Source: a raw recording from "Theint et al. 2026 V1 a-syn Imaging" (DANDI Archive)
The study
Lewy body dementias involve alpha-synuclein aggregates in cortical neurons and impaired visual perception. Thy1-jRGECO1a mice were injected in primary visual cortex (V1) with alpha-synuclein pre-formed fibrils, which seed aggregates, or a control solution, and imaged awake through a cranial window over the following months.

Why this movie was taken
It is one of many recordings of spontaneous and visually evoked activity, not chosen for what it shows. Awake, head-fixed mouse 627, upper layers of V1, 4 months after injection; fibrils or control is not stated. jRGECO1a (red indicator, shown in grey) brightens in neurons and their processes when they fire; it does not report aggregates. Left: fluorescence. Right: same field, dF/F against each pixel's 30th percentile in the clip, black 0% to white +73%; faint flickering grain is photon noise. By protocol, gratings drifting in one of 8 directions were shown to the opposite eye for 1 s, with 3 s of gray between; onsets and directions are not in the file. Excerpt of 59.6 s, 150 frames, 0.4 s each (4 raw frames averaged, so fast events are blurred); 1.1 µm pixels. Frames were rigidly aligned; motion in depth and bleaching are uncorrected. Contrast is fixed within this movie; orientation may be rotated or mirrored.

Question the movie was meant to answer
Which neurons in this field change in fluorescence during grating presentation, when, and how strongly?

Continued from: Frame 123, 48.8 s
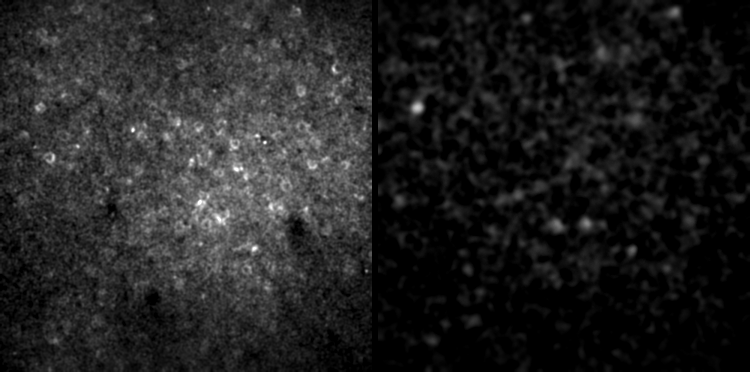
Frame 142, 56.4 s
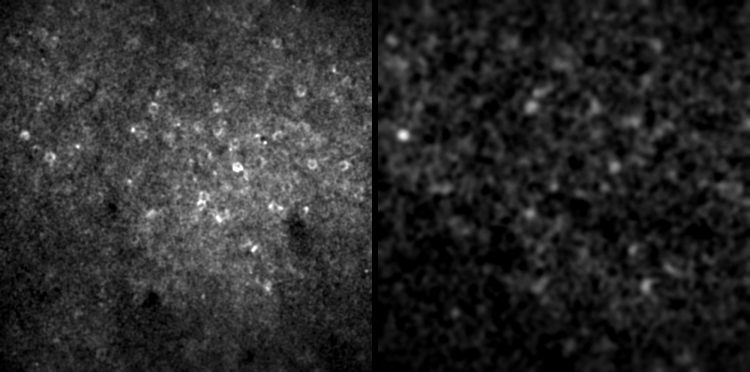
Layer 2/3 alternates between near-silent lows, in which the central soma fires, and active rounds with quite different cells. Neuropil signal surges once more at 49.2 s and is gone by 50.0 s, when the edge neuron that held its calcium at 48.8 s is at baseline. The central soma is then climbing: it peaks at about 31% dF/F at 50.4 s, and again at 50% at 54.4 s, 4.0 s later, each time in a dark field. It is only starting to rise at 50.0 and 54.0 s.

At 52.8 s about ten scattered somata are raised, several strongly, over only moderate neuropil signal; nearly all are lost by 53.6 s. At 55.2 s neuropil is somewhat higher, yet just two nearby somata near the centre reach the top of the scale, and they fade by 56.4 s. Neuropil strength and the number of strongly firing cells thus part company between these two rounds.

A different edge soma is strong at 52.8 s, low at 54.0 s and raised again at 56.4 s in the same place. Two separate bursts are likely, perhaps to successive gratings.

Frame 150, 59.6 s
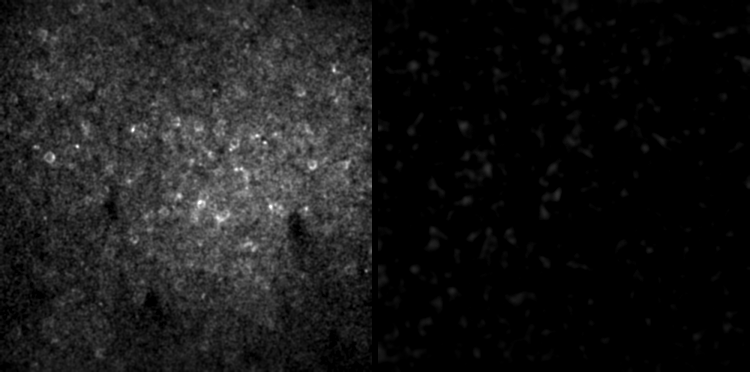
Layer 2/3 goes quiet around one strongly active neuron, the central soma, and ends with almost no cell above baseline. The edge soma holds its calcium through 56.8 s, when a few others rise near the centre, and another cell at the edge flashes at 57.2 s, but by 57.6 s all have faded. The edge soma dims in steps, 64, 34 and 8% dF/F, as its firing wanes, and is too dim at rest to outline.

Neuropil falls in steps to a deep low by 58.4 s, as waning shared input would produce. Against it, the central soma is bright at 57.6 s, reaches the top of the scale at 58.0 s and fades to baseline by 59.2 s with its body still faintly visible. This burst follows the one at 54.4 s by about 4 s, and it is the strongest in the recording. The patch beside it is weakly raised at 58.4-58.8 s as the soma dims, suggesting a neighbour or process with its own time course.

By 59.6 s only faint patches return. The 4 s spacing fits the grating cycle, so this firing is probably stimulus-linked, but without onset times it cannot be assigned to the grating or to the gray that follows.

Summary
Layer 2/3 pyramidal cells of V1 fire sparsely: spikes admit calcium, jRGECO1a brightens, and clearance dims it again. Here activity ran in a clear 4.0 s cycle. The neuropil signal rose and fell by about 16% on average per cycle (peaks near 5.2, 9.2, 13.2, 17.2, 21.2, 28.8, 32.8, 45.2 s), and scattered neurons fired with it. A dozen or more were raised at the busiest moments (5.2, 24.0, 33.2, 36.8, 45.2, 48.0 s), almost none in the lows. Membership changed from cycle to cycle.

The central soma kept the same interval but fired late, about 0.8-1.2 s after the usual neuropil peak, in all 15 cycles (strongest at 6.0, 14.0, 26.4, 38.4, 46.4 and 58.0 s). A second soma near the field's edge shared this phase in many of them. Many cells lost their signal within 0.4 s, as the fast decay of jRGECO1a in these mice allows (half-decay 0.11-0.18 s under anaesthesia, PMC6181368). Cells held longer, such as one at 32.8-33.6 s and an edge cell at 48.0-48.8 s, were probably still firing. Cell outlines and compact reference spots stayed constant, so movement in depth explains little of this, although small shifts cannot be excluded.

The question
The movie answers this partly. It shows which somata changed, when, and roughly how strongly: the brightest reach the +73% display limit, the central soma 24-73% per cycle at its peaks, and most others less. The 4 s rhythm matches the protocol's 1 s grating plus 3 s gray. Of 89 recurrently active sites, 49 kept to it, against none of 19 in a spontaneous recording from the same mouse (a different field). Much of the activity is therefore probably stimulus-linked.

It does not show which part of the cycle is the grating, because onsets are missing; most cells fire in one part, a smaller group just afterwards. Directions are missing too, so orientation tuning and any effect of fibrils cannot be judged. Arousal or eye movements locked to the screen could also contribute.

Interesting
1. The central soma fires in every cycle, when neuropil and most cells are falling silent. Since several directions must have been shown, it is not strongly direction-selective. It may respond to grating offset, or be suppressed during gratings and rebound. Confidence is high for the rhythm and low for the cause. Stimulus times, and gratings of different durations, would test it.

2. Neuropil repeats more regularly than single cells. More cells are active when it is high, but the match is loose: more strongly active cells at 52.8 s than at 55.2 s, although neuropil is lower. In other mice, V1 neuropil responses to gratings were also more reliable than those of neighbouring cells (PMC5519560). It may carry incoming axons and dendrites of silent cells. Confidence is moderate. Separately labelled axons could test it.

3. Several compact spots stay bright from 0.0 to 59.6 s, one next to the leading cell of 45.2 s, and do not follow the cycle. They may be lysosomal indicator, as reported for jRGECO1a (PMC4846379), and explain why fading cells seem to shrink to spots. Their persistence is clear, their identity a guess. Co-staining for LAMP1 would test it, with an aggregate stain such as phospho-synuclein as a separate check.

